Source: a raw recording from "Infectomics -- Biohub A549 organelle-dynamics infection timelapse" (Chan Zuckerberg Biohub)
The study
A collection of live A549 human lung adenocarcinoma cells carrying fluorescent reporters, imaged in 3D over time on the Mantis label-free and light-sheet microscope, uninfected or infected with Zika or Dengue virus. With this marker there are 45 Zika fields (five wells) and 9 uninfected fields (one well).

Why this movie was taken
It is one of the Zika fields (MOI 5), not chosen for what it shows. Left: fluorescence, green = SEC61B (endoplasmic reticulum), magenta = pAL17 (viral infection reporter). From general knowledge, not the record, such sensors are anchored in the endoplasmic reticulum and move into the nucleus once the viral protease cuts them. Right: label-free phase of the same field, one plane. 57 frames, 30 min apart, 5 to 33 h after infection (taking the archive's 'hours post perturbation' as the first frame); 0.260 µm per pixel. Nine frames are empty and shown black. Fluorescence is a projection that may not span the cells' whole depth, shown with gamma 0.7 and fixed contrast; the brightest parts can saturate. Bleaching, drift and focus are uncorrected. Fields of one well can overlap.

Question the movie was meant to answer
How do the endoplasmic reticulum marker, the infection reporter and cell shape behave over time in cells exposed to Zika virus, and do cells differ?

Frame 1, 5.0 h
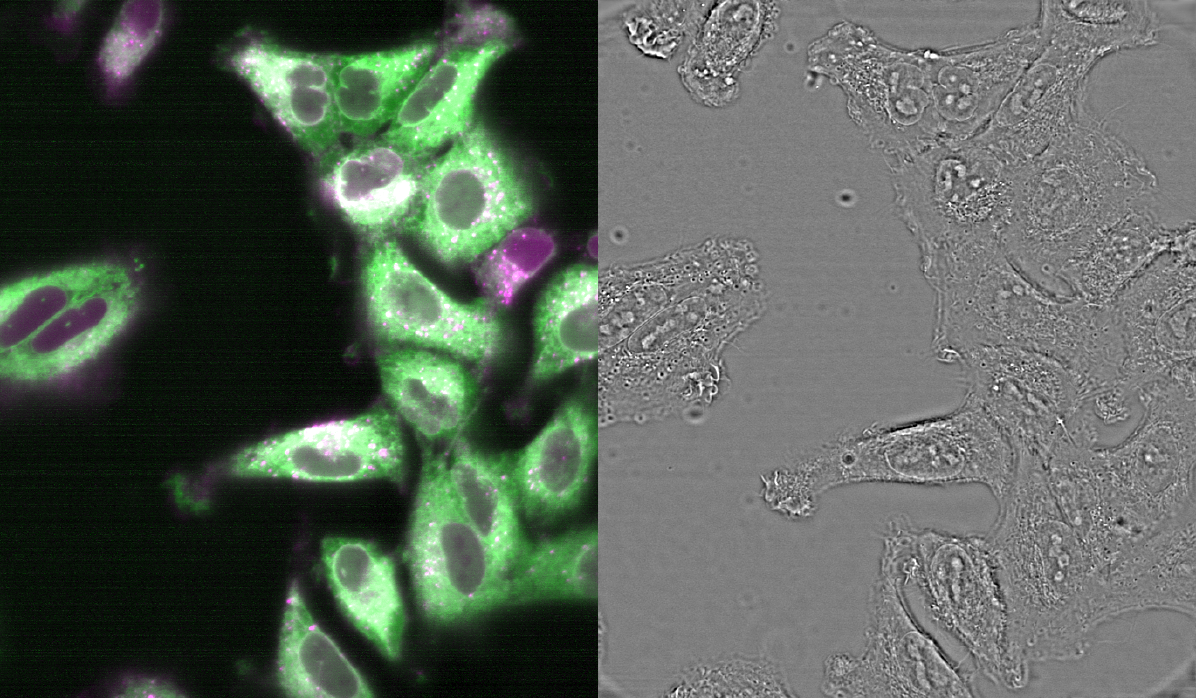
These A549 lung epithelial cells carry SEC61B, a subunit of the translocon channel, which marks the endoplasmic reticulum (ER) where secreted and membrane proteins are made. The ER fills the cytoplasm as a dense network continuous with the nuclear envelope, seen here as a rim around most nuclei. Zika depends on this membrane: in other work its RNA is translated there, its NS2B-NS3 protease cuts the viral polyprotein there, and the ER is remodelled into replication sites. If pAL17 is an ER-anchored sensor, cleavage should send its signal into the nucleus, so the experiment can time protease activity against ER and shape changes cell by cell.

At 5 h most cells look uncommitted: they are spread and attached, and their nuclei are dim compared with the cytoplasm. pAL17 overlaps the ER and also fills small puncta, possibly endosomes or lysosomes holding reporter; uninfected cells of the same experiment carry similar puncta. Cells already differ. Two abutting nuclei at the left edge, probably of two touching cells, hold more pAL17 than SEC61B, and a cell beside the cluster has little SEC61B but a pAL17-filled nucleus. Such nuclei also occur without virus, so uneven reporter expression or leak is the likelier reading this soon. One cell packs both markers into a cap against its lobed nucleus; this resembles infected-cell ER, but bright caps occur in uninfected cells too.

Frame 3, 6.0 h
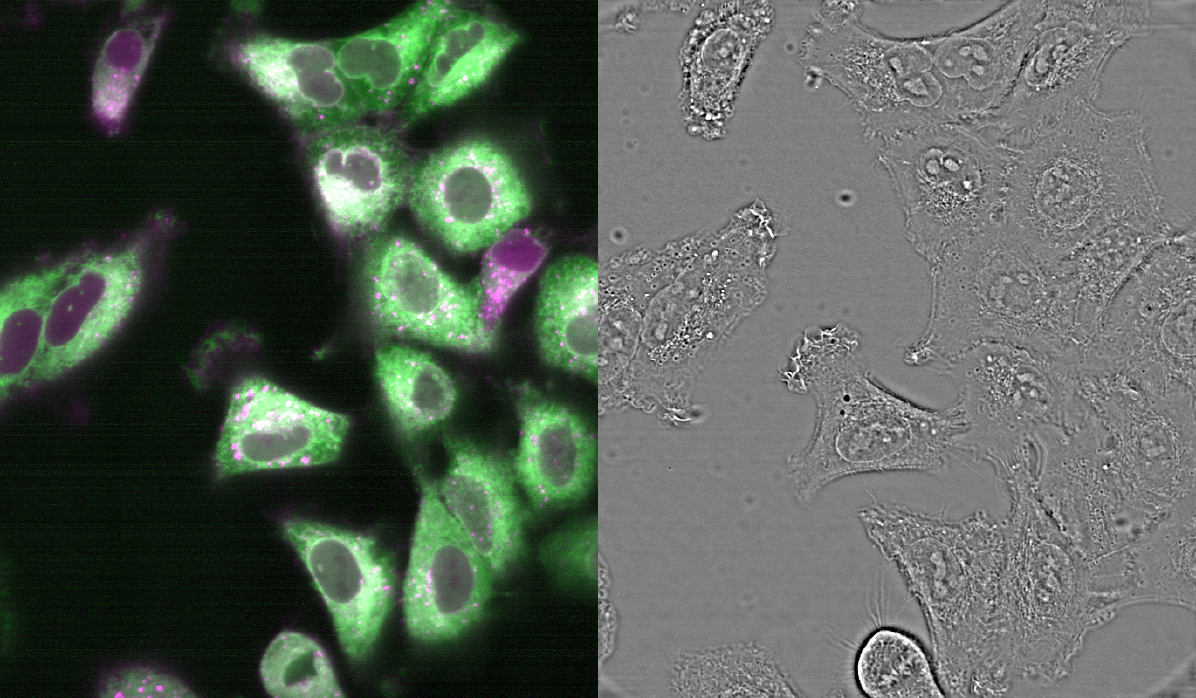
One cell at the lower edge has entered mitosis, so at least this cell is still cycling an hour into the recording. It was flat and attached at 5.5 h; by 6.0 h it has rounded up, with fine retraction fibres still holding the substrate. SEC61B and pAL17 surround a dark bar that is probably the chromosomes near metaphase, because ER membranes are normally kept off the spindle and chromosomes. This rounding is not virus-induced death.

No cell clearly starts moving pAL17 into its nucleus. The nuclei already rich in it stay so, as does one in the cell at the upper left edge, now fully in view. That fits a pre-existing difference, though early cleavage remains possible.

The cell with the ER cap loosens it into a broader network, which weakens the case for a fixed viral structure. The elongated cell pulls away from the cluster, shortens and ruffles at its free edge, and its pAL17 puncta become more prominent, perhaps through endosomal or lysosomal build-up.

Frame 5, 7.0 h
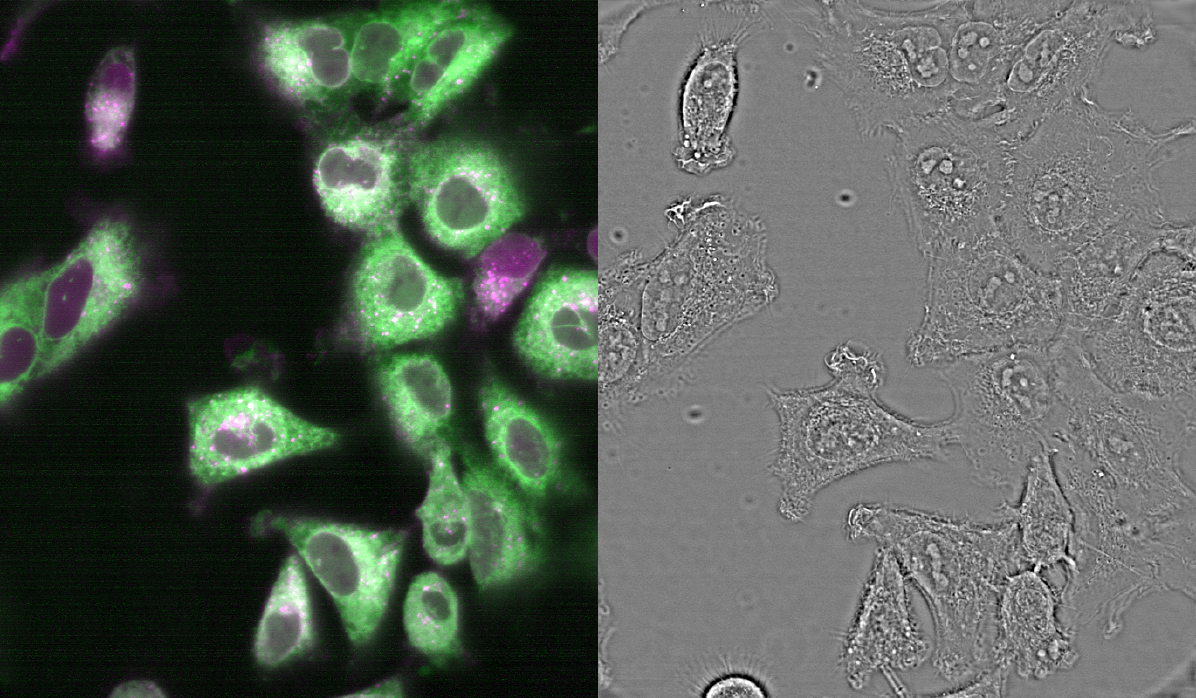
Cell division now dominates this field: two cells have divided within the hour, and a third is probably entering mitosis. The cell rounded up at the lower edge has given way to a small, spreading daughter with a re-formed nucleus, its sister probably near the frame edge, which supports the metaphase reading. A cluster cell with an intact interphase nucleus at 6.0 h had excluded SEC61B from a two-lobed chromosome area by 6.5 h and is two small daughters now. ER fills the centre of the upper daughter's ring-like nucleus, as expected when membrane re-forms around telophase chromosomes. Both daughters received pAL17 puncta. Another cell at the lower edge has just rounded up on retraction fibres.

The daughters' nuclei stay dimmer than their cytoplasm, and no other cell clearly gains nuclear pAL17, so protease activity is not evident. In the isolated migrating cell, puncta gather beside and over the nucleus, probably by inward transport along microtubules, which fits endosomes or lysosomes.

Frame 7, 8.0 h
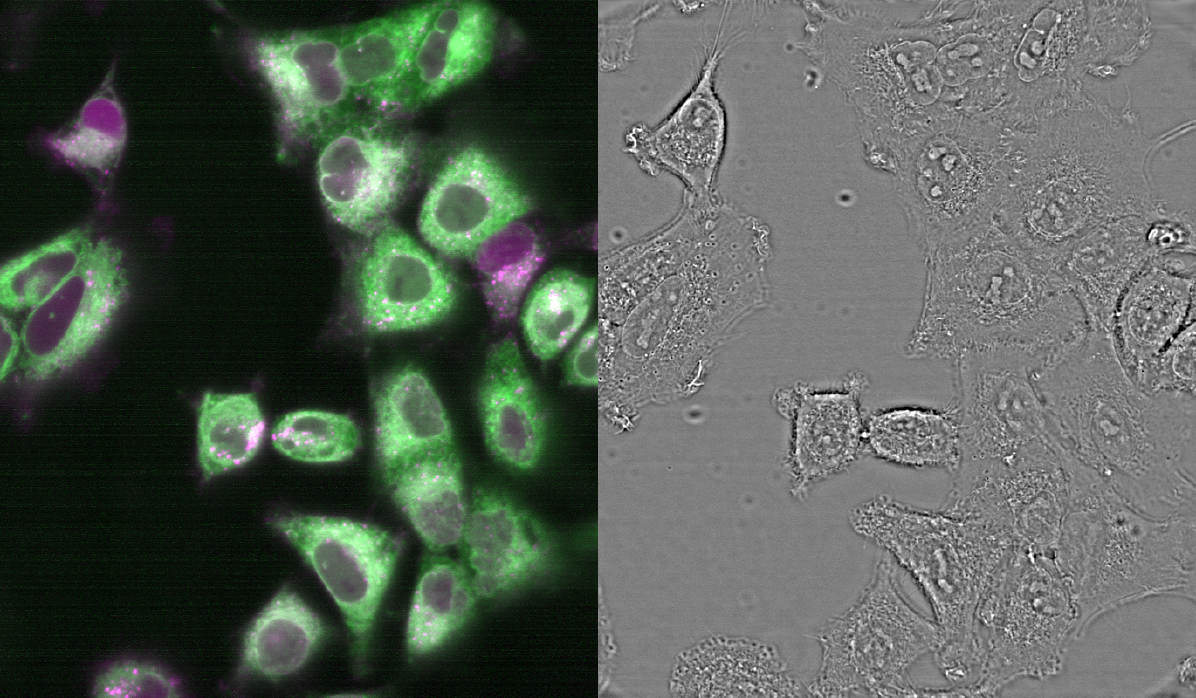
Division still dominates this field. The isolated migrating cell has rounded up by 7.5 h, with SEC61B pushed away from a dark central zone that probably holds the chromosomes. By 8.0 h it has become two daughters joined by a narrow bridge, probably late cytokinesis. Their pAL17 puncta crowd the sides facing the bridge, so both inherit them; the puncta that gathered by its nucleus an hour earlier may have been part of preparing for mitosis. A right-edge cell also rounds up, then yields two compact cells. At the left edge, one of the two touching cells rounds up by 7.5 h and presses into its neighbour's nucleus, leaving compact, re-forming daughters by 8.0 h. The lower-edge cell that was round at 7.0 h is flat again with a pAL17-rich nucleus, so it has probably divided too.

The daughters seen at 7.0 h respread within half an hour, their nuclei enlarging as the ER network expands around them, so division proceeds normally despite virus exposure. The left-edge division shows that pAL17 already in a nucleus does not bar a cell from mitosis.

Nuclear pAL17 rises sharply in the upper-left cell, to nearly twice its 7.0 h level, as it retracts into a compact, branched shape. This may be early cleavage, but that nucleus was already rich in reporter and thickening could brighten it. The new daughters show no comparable nuclear shift.

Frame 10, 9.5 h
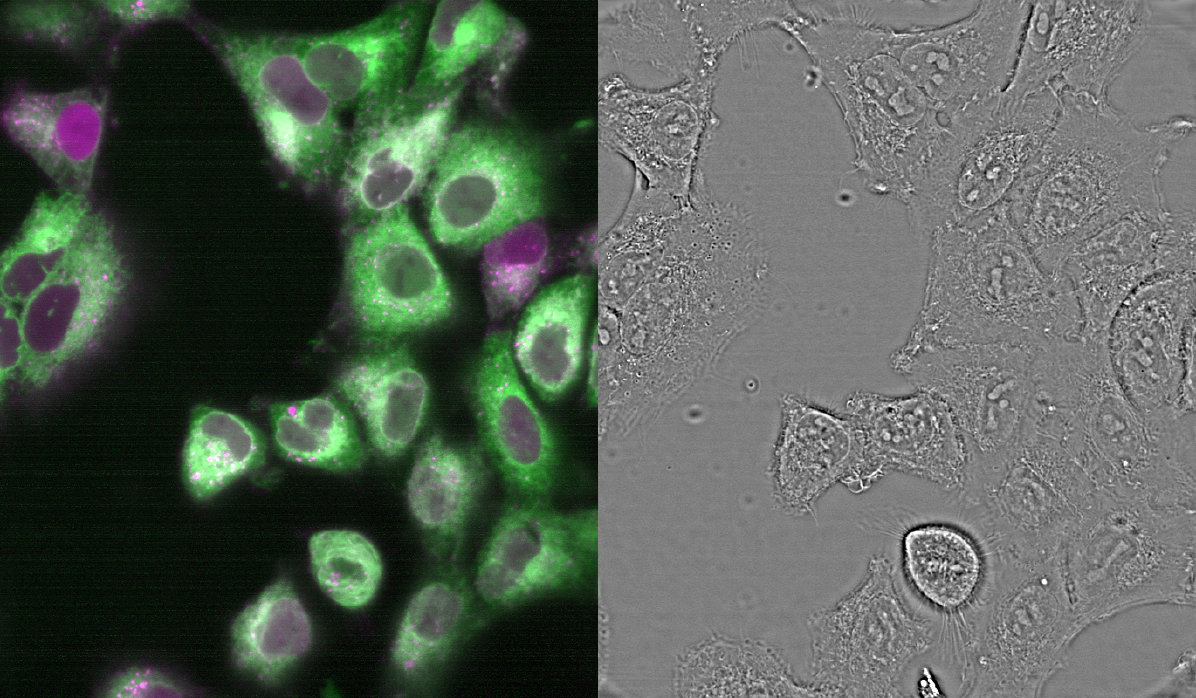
Cell cycling continues: the spread triangular cell in the lower cluster has entered mitosis since 8.5 h. By 9.5 h it is round on retraction fibres, its ER excluded from a central zone where phase shows a bar-like texture, probably chromosomes near metaphase.

The isolated cell's daughters are completing their return to interphase. Their nuclei had re-formed by 8.5 h while a thin bridge still joined them; both have since spread and now touch. Their nuclei are indented around dense ER, and in the daughter farther from the cluster, pAL17 puncta have moved from the bridge side to this pocket. That fits endosomes or lysosomes regathering around a repositioned centrosome, though the centrosome is unlabelled.

The upper-left cell's nuclear pAL17 brightens as the cell flattens and re-spreads. This weakens my thickening explanation and favours real nuclear accumulation, perhaps from protease cleavage, but its early head start still allows leak or high expression. Most other nuclei remain dimmer than their cytoplasm.

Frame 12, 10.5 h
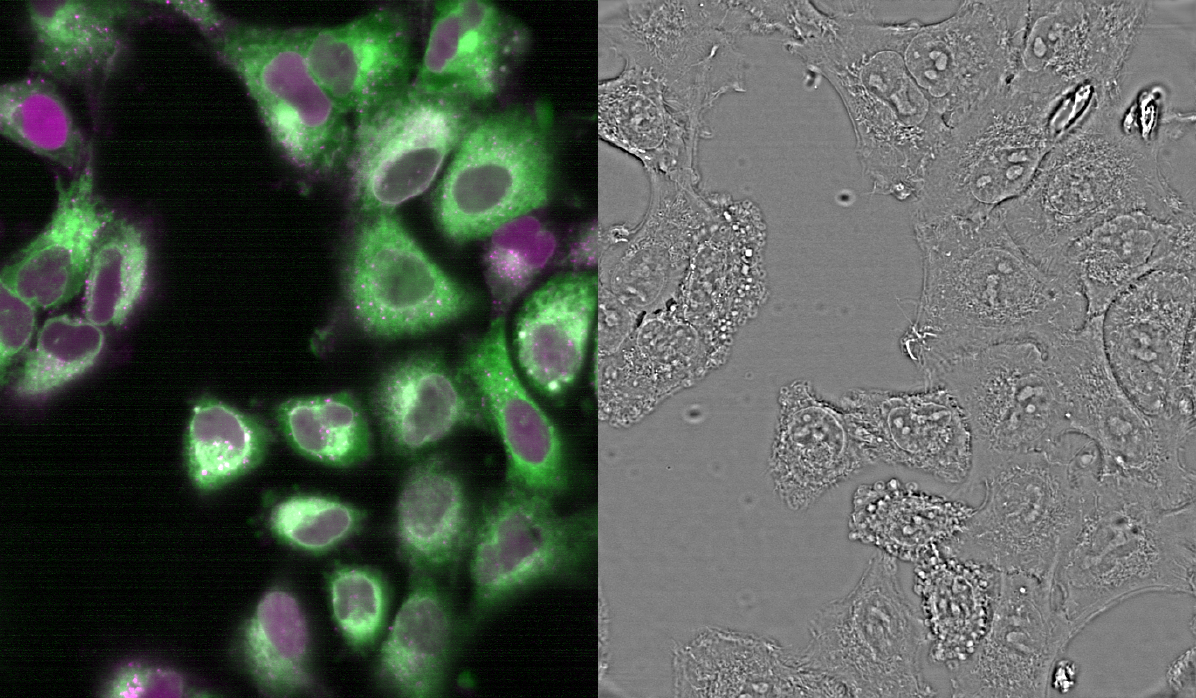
Two more cells complete mitosis, so 10.5 h into Zika exposure the population is still cycling. The lower-cluster cell seen in probable metaphase has divided by 10.0 h into two daughters with small re-forming nuclei. By 10.5 h SEC61B outlines those nuclei sharply and their cytoplasm is respreading.

A cell on the left edge goes faster: flat with a large intact nucleus at 9.5 h, rounded on retraction fibres at 10.0 h, and apparently two flattened daughters with enclosed nuclei at 10.5 h. It is the remaining one of the two touching cells, whose nuclear pAL17 had stayed level since 5 h, so that signal was probably background rather than protease activity. Both new pairs have knobbly margins in phase, probably the membrane blebbing and ruffling that often accompany post-mitotic respreading. That their nuclei re-form normally argues against reading this as death.

The ER begins to condense in a few cells. The older isolated daughters brighten the dense ER in their nuclear pockets and add the first intense SEC61B blobs, as does the round right-edge cell; few pAL17 puncta remain in the pockets. Nuclear pAL17 keeps climbing in the upper-left outlier but not in the right-edge one. A few other nuclei, including that of a large upper cell, look slightly richer in pAL17, but the change is too small to call protease cleavage.

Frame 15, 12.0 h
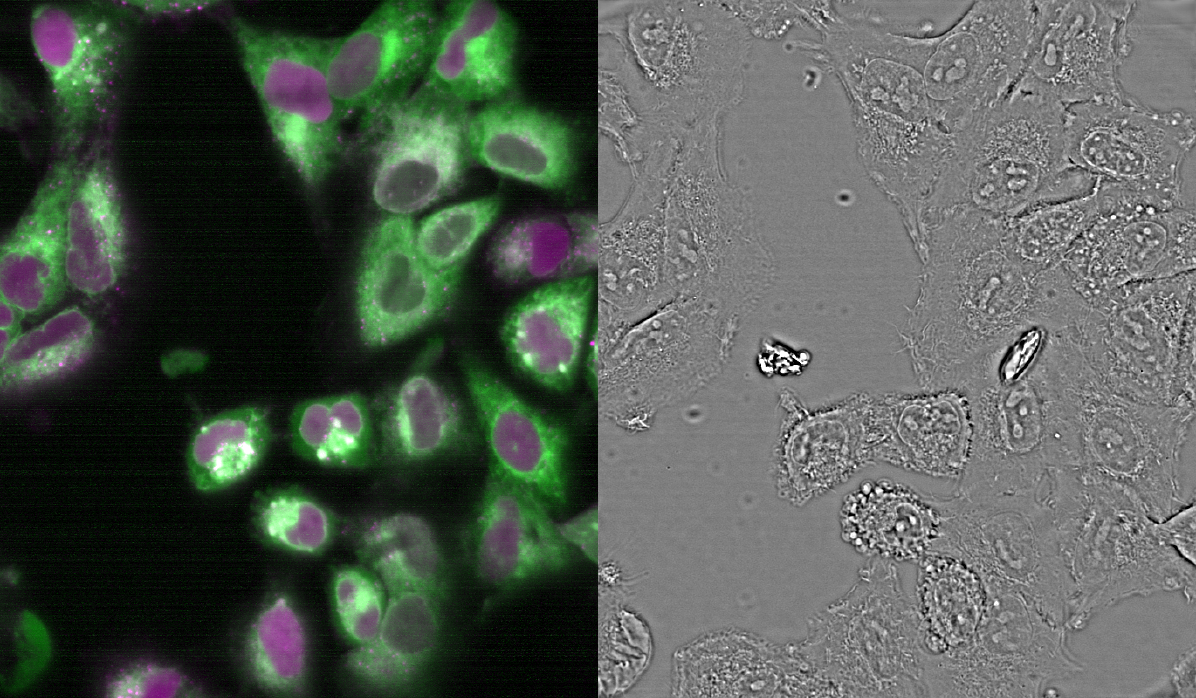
Several cells now show two changes together that fit Zika taking over the ER: pAL17 rises in nuclei while SEC61B condenses beside them. Both daughters of the isolated cell pack ER into a dense mass with large bright blobs against their indented nuclei, and the round right-edge cell enlarges similar blobs around its nucleus. In other A549 work, Zika replication vesicles and modified ER gather on one side of the nucleus at the microtubule-organising centre (PMC13288479), which suits these one-sided masses; ER stress or reporter aggregation could also contribute.

The nuclear pAL17 gain is gradual and modest, about a third above 9.5 h in the daughters and a large upper cell and less in the elongated right-hand cell, but it comes while cytoplasmic pAL17 fades. Its spread over several cells favours protease cleavage over leak. A similar ER-anchored sensor begins entering nuclei about 8 h after dengue infection and not in mock-infected cells (PMC9640912).

Cells still differ. An upper-right cell rounds up at 11.0 h, divides by 11.5 h and yields flat daughters with pAL17-poor nuclei, so it is probably uninfected or earlier in infection. The lower-cluster daughters instead stay compact and blebbed two hours after dividing, with ER gathered to one side, so their margins are no longer simply post-mitotic respreading.

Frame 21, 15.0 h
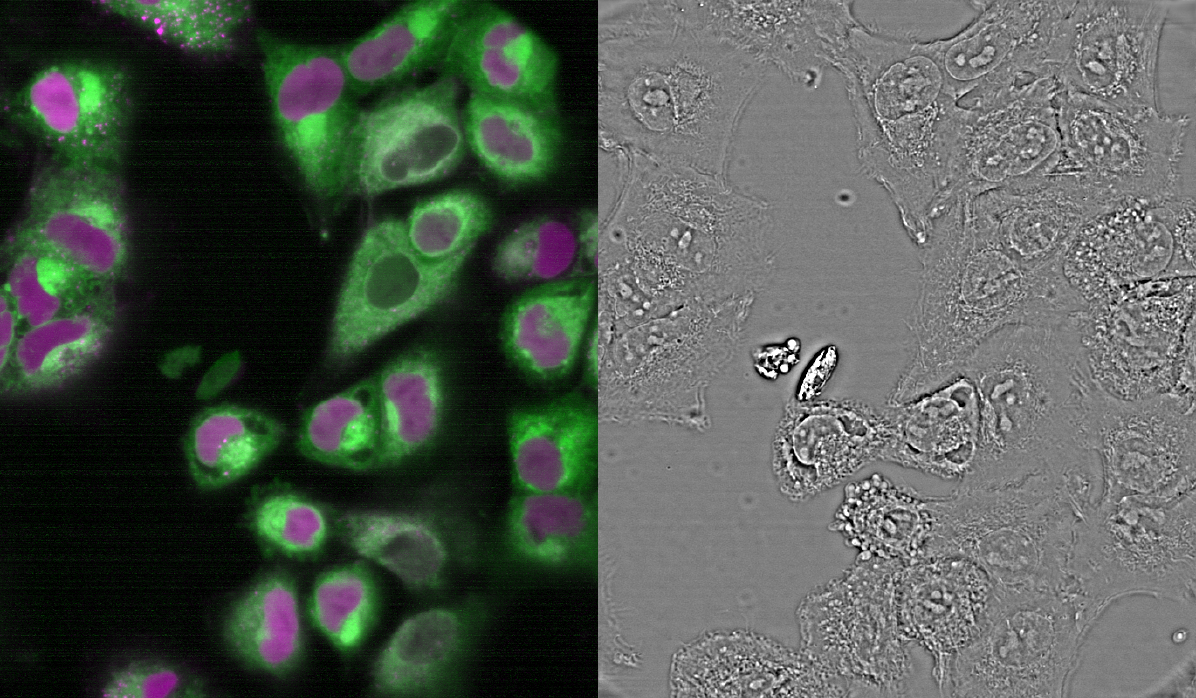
The infection signature spreads: most cells now combine a pAL17-rich nucleus with SEC61B gathered into a compact mass beside or indenting it. Strongly pAL17-positive nuclei have roughly tripled since 12.0 h. Cells with dim nuclei then, including one at the upper right and the smaller of the central pair, have gained signal gradually. This staggered rise favours Zika protease cleavage starting at different times; uninfected fields of the same experiment show no such rise.

In the isolated daughters, bright ER blobs shrink away by about 14.0 h, leaving a smoother mass, so the blobs were transient; viral remodelling of the ER is the likely cause. Marker-free vacuoles then open in one daughter by 14.0 h and in its sister by 14.5–15.0 h. Zika causes ER-derived cytoplasmic vacuoles in other work (PMC6971992), but whether these come from ER or endocytic membrane is unclear.

The larger central cell, the cell above it and two lower cells keep dim nuclei and ER without a compact mass, so they are probably uninfected or delayed. The cell above is the one whose ER formed a cap at 5 h, so that cap was not an early sign of infection. One lower-cluster daughter stays blebbed while the other respreads, so persistent blebbing was not shared by both. No cell clearly divides.

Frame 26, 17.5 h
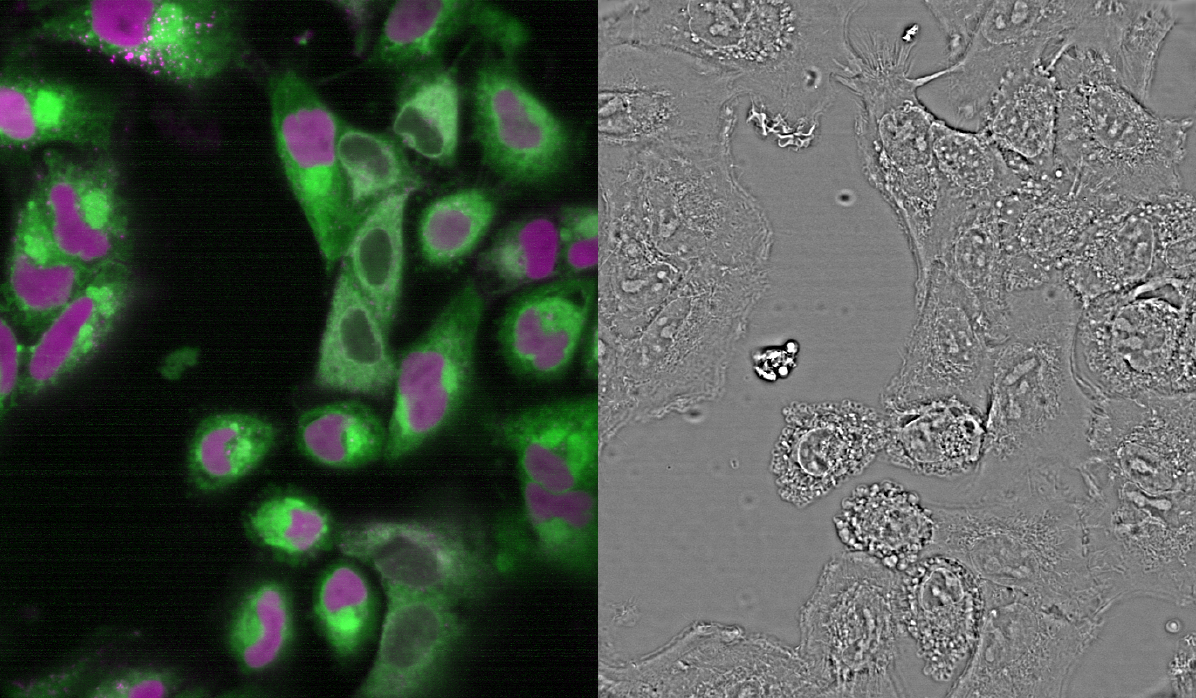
The field has split into cells that still cycle and cells in the infected state. The larger central cell, read as uninfected or delayed, rounds up on retraction fibres by 15.5 h with SEC61B excluded from its centre, forms two daughters by 16.0 h and respreads. A neighbour above it, the cell that began with an ER cap, follows: interphase at 16.5 h, rounded at 17.0 h, two daughters at 17.5 h. All four re-formed nuclei remain pAL17-poor and their ER is not condensed into masses, so these cells show little sign of protease activity.

No cell with a strongly pAL17-rich nucleus visibly divides in this interval. Zika may stop the cycle, as reported in neural progenitors (PMC5133962), but few divisions occurred. The isolated daughters came from a division at 8 h and turned positive later, so any block probably comes after early infection.

Their large vacuoles disappear by about 16.0 h, so these were transient. A marker-free cavity stays open longer at the margin of the round right-edge cell, still present at 17.5 h. The daughters' ER stays condensed beside indented nuclei, while phase shows increasingly granular, knobbly surfaces, probably blebbing or small vesicles, without detachment.

